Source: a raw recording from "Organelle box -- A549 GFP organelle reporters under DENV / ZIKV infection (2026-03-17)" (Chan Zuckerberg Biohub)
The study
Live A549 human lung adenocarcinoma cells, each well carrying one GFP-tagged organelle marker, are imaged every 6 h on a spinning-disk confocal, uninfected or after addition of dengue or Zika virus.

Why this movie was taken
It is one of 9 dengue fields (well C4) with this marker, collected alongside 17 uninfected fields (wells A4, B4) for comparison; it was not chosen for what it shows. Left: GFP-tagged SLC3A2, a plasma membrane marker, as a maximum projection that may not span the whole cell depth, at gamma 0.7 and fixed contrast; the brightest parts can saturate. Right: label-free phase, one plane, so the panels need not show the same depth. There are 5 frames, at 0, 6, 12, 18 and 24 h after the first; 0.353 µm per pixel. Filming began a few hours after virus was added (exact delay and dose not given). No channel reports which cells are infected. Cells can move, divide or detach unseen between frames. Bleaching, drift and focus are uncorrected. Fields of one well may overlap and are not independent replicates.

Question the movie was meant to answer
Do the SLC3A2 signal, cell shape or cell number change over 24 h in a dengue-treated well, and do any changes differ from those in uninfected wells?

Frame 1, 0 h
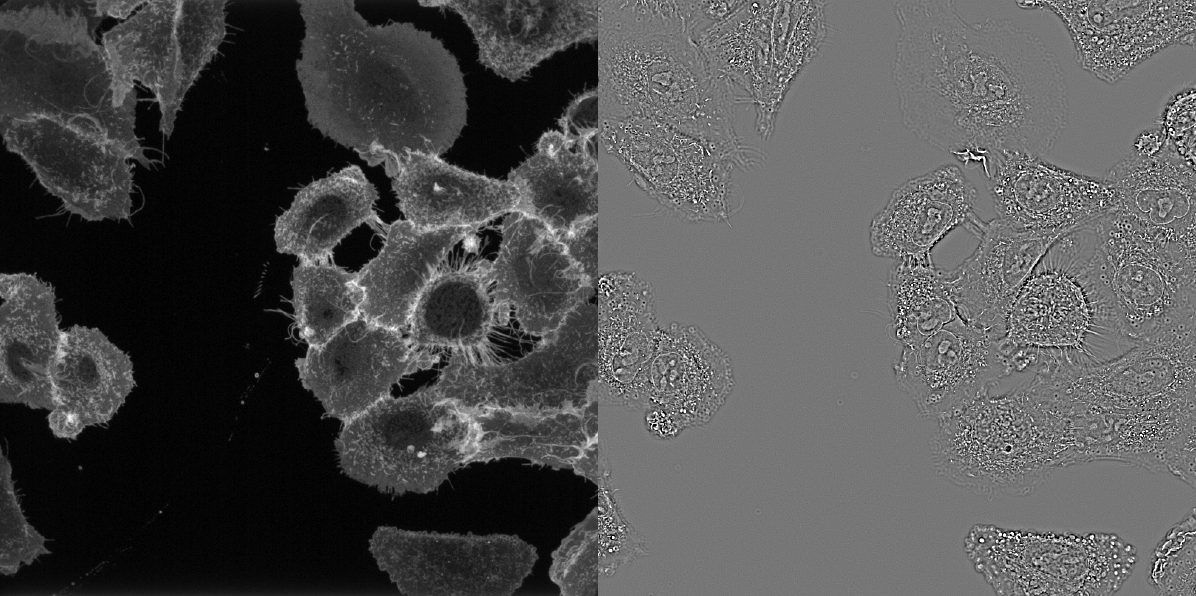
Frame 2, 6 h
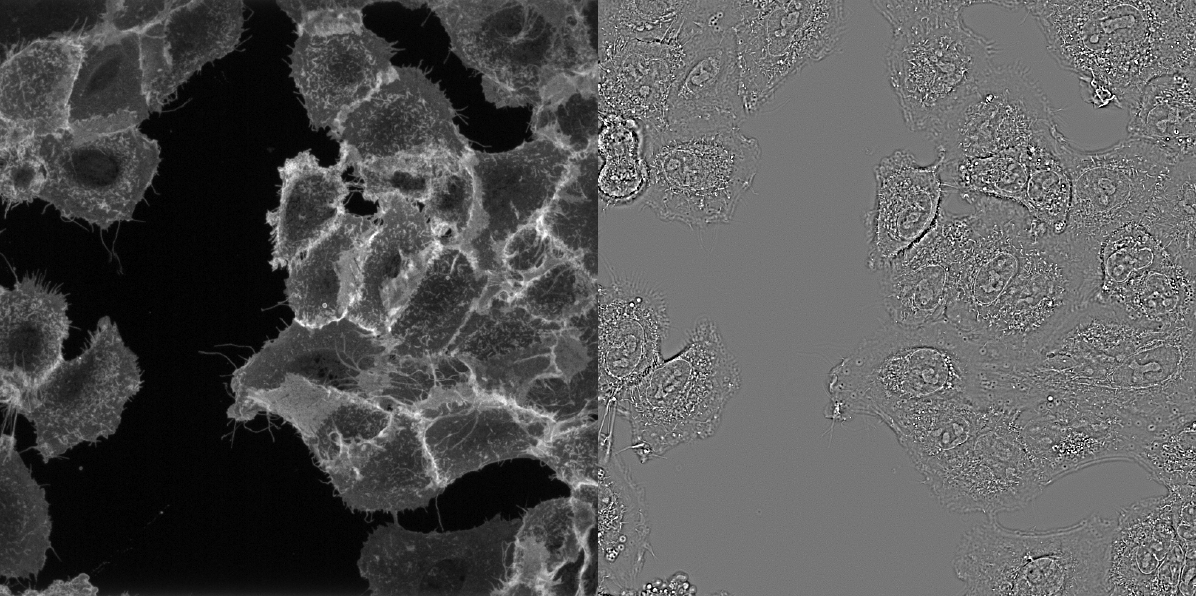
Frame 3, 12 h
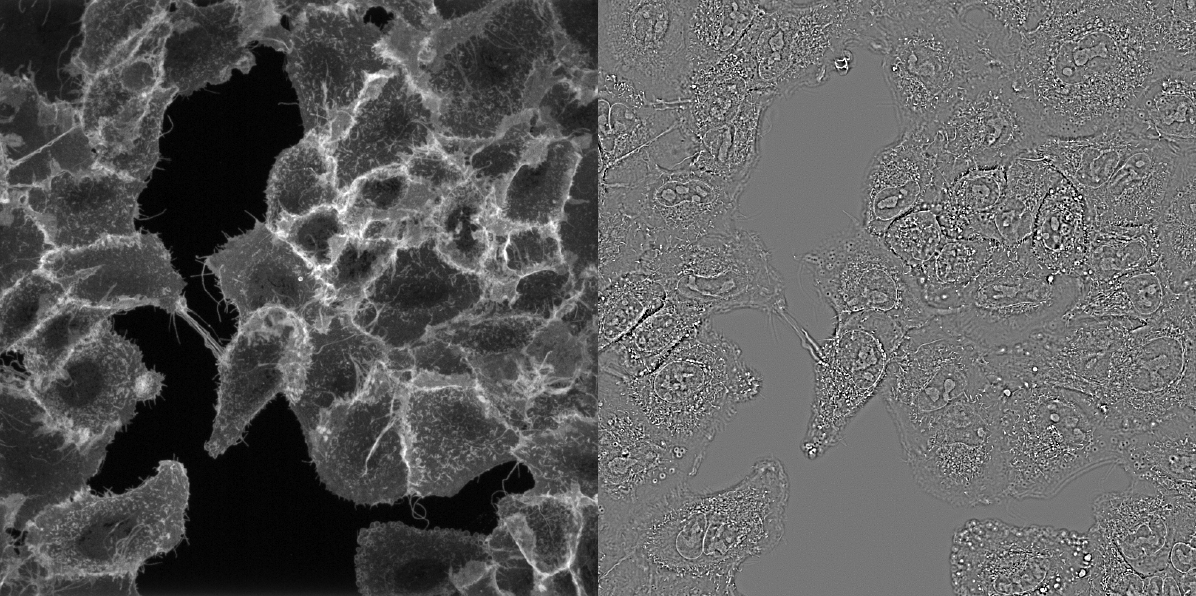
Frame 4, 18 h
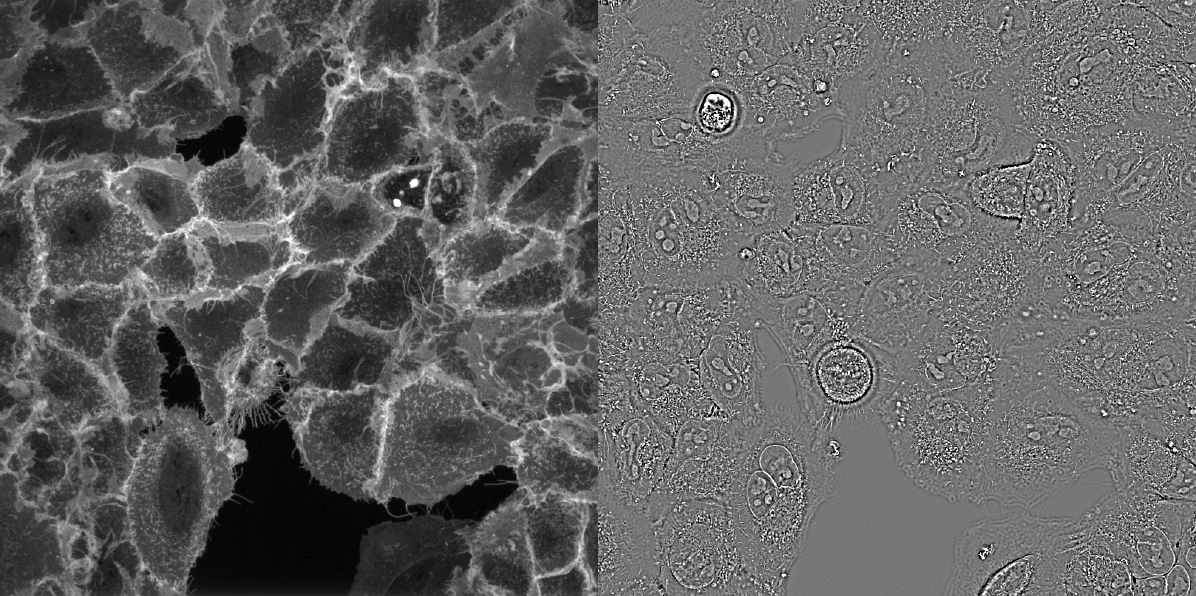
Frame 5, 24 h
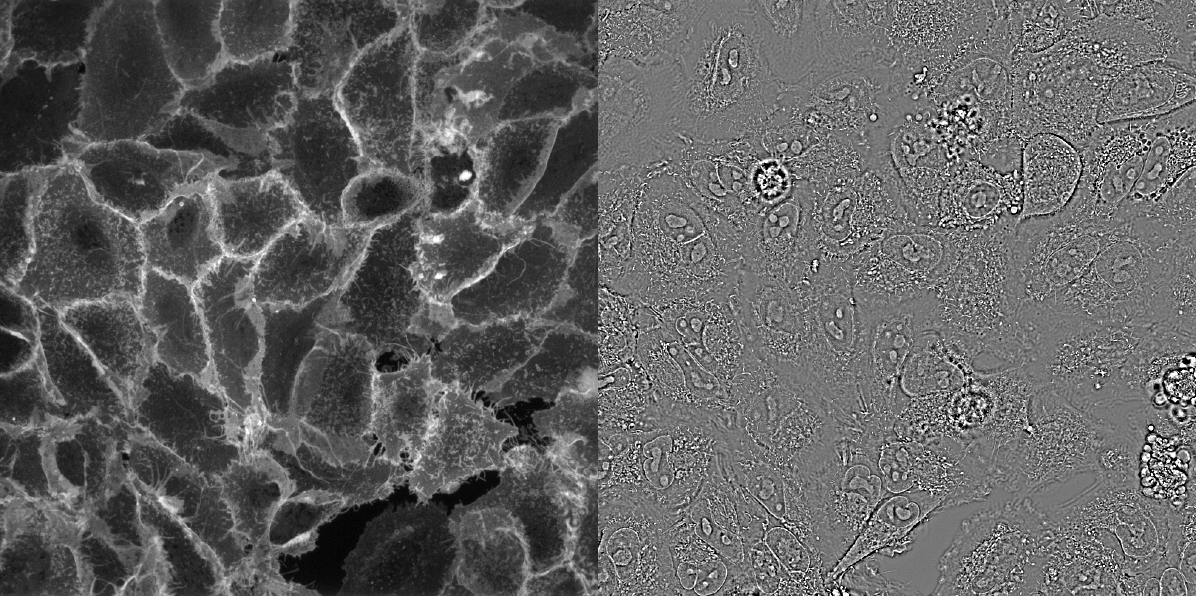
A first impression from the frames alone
Dark-centred, sharply outlined cells persist for at least 6 h, one holding intense compact SLC3A2 spots: possible cell-in-cell or domed, extruding cells. Seen: dark interiors inside a sharp SLC3A2 rim, a straight or curved shared border with a hard phase edge, and two intense spots plus a fainter one at 18 h. One spot lies in a cell at the same place at 24 h. The 12 h patched cell is close enough to be a precursor, but identity is not tracked. Established: a host cell deformed around an engulfed neighbour can look crescent or D-shaped, and an engulfed cell's membrane proteins end up in a degradative vacuole. Inference: the spots are condensed plasma membrane from an engulfed cell or debris, or endocytosed or aggregated SLC3A2. The dark centres may simply be thick cells whose roof is missed by the projection. The intense spots are not explained by height alone.

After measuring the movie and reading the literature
Thick domed cells, not clearly cell-in-cell
The dark-centred, sharply outlined cells are most likely tall, domed cells whose tops the imaging missed; similar cells occur without virus, and what made the few very bright spots inside two of the pictured cells cannot be told from this movie.

Two tests that would decide this cannot be run: a full-height stack, to show the roof and any enclosed cell, and a lysosome marker, to show where the spots lie. One test I ran came out against my reading: the dark floors are not measurably smoother than ordinary ones.

The question was whether a few dark-centred, sharply outlined A549 cells in a dengue-treated well are cells swallowed by neighbours or being pushed out of the layer.

The objects are real. At 18 h two adjoining cells share a straight SLC3A2 border matched by a hard phase edge; the left holds two saturated spots and a faint third. At 24 h a D-shaped cell holds one. The spots are about 2.5 µm across and at least 7 to 12 times brighter than their surroundings. Spot-free floors read 14-18 against 21-42 in six ordinary patches, so "dark" is right, though an equally dark oval cell has no spots.

The likeliest reading is tall cells whose roof lies above the projected slab; the record warns of this, so projection could itself make the dark centres. Saturation hides the true brightness of the spots. No averaging is involved.

Such cells are common without virus. From phase-edge crops I counted by eye 28 domed cell-frames, 17 of them in uninfected fields, including a near-twin of the D-shaped cell and a patched dark cell.

The spots are less settled. Saturated compact spots sat on dark floors in 3 of 11 dengue domed cell-frames and 0 of 17 uninfected, a count against my dismissal of a virus effect. But two of the three may be one cell, all dengue fields are one well, an uninfected cell outside the count has a saturated patch, and large spots overall are no commoner in dengue fields. No dengue effect is claimed or excluded.

Cell-in-cell is not favoured: the 18 h cells lie side by side, with no crescent nucleus or closed vacuole seen, the usual criteria. An adjoining pair at 6 h, where one cell stood at 0 h, makes sisters plausible. Extrusion stays possible for the D cell.

Debris is not excluded for the spots: three of four positions show no refractile body, one is at percentile 0.88, in a single plane. Internal or folded membrane is slightly preferred. Lysosomal SLC3A2 is published in other cells; only the size of these spots in domed A549 cells is left, cause untested.

No source paper was found.

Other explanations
1. Cell-in-cell or entosis (about 10%). For: curved boundaries, halo round the 24 h spot. Against: at 18 h each cell has its own outline and they meet at one septum; the right cell shows a nucleus; no crescent nucleus or closed vacuole round a whole cell seen. 
2. Debris on or under the cells (about 30% for the spots). For: fluorescent clumps beside and below the D cell at 24 h (about 450,140; 437,238; 438,275), and one spot at phase percentile 0.88. Against: the other three positions are not refractile in the available plane.
3. Extrusion (about 15% for the D cell; overlaps with doming). For: rounded, hard outline. Against: floor signal remains at 24 h; no departure seen, movie ends.
4. Sister cells not yet respread (about 35%; compatible with the best explanation). For: one cell at 0 h, pair at 6 h. Against: 12 h or more is long; no division seen.
5. Dengue effect (about 10%). For: saturated compact spots on dark floors in 3 of 11 dengue domed cell-frames (DENV_1 6 h, main 18 h, main 24 h) and 0 of 17 uninfected in the same crop set; spots or patches of any brightness 3 of 11 against 3 of 17. Against: one saturated patch on such a floor lies in an uninfected cell outside that set, U2_8 6 h (126,174); large compact spots overall are no commoner, 25 in 12.2 covered field-equivalents against 27 in 10.3; all dengue fields are one well and two of the three may be one cell.
6. Lower reporter level: not excluded for the dark floors; the bright rims argue against it.

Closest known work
Nearest: PMC5868845 (opened in passages): 4F2hc (SLC3A2) moves from plasma membrane to Lamp1-positive lysosomes after amino-acid stimulation in Flp-In 293 cells, aided by Girdin. Same protein and possible destination; different cell line and trigger, and Lamp1 proof is absent here. What is left as new is only spots about 2.5 µm across in a few domed A549 cells, cause unknown. 
PMC6856120 (opened in passages): LAT1, the partner of 4F2hc, is internalised after PKC activation in HeLa. Different trigger and cell. 
PMC5505699 (opened in passages): dividing cells can enter adherent neighbours, constitutively in MCF7 and HCT116, with z-sections showing enclosure; enclosure not seen here. 
PMC7563411 (opened in passages): criteria of one cell inside another, crescent host nucleus and entotic vacuole; not met here. 
PMC7822940 (opened in passages): acidification of entotic vacuoles; not testable here. 
PMC11852777 (abstract opening only): live extrusion of measles-infected airway cells; different virus and cell type.

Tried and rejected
Dark-floor count with bright pixels: rejected; it missed the visible U1_3 case and the D cell's spot, and its output was truncated. Spot-contrast ranking recovered the main spots; its top hit, U2_5 12 h, is a membrane tangle. Local-median spot count recovered the 18 h and 24 h spots but includes junction knots. Phase-edge crops: shuffled, but GFP and phase were shown together and the study movie was recognisable, so not truly blind; 23 of 143 crops were not shown; many crops were ordinary edges; the main D cell, the 18 h pair and U1_3 were recovered, the U2_8 6 h (126,174) cell was not among those counted. Claim withdrawn: that the interiors are barely darker than neighbours and that their floors are smoother. Cell tracking over 6 h gaps was not attempted; only global shift. Folder other8, which I had not opened, was not used.

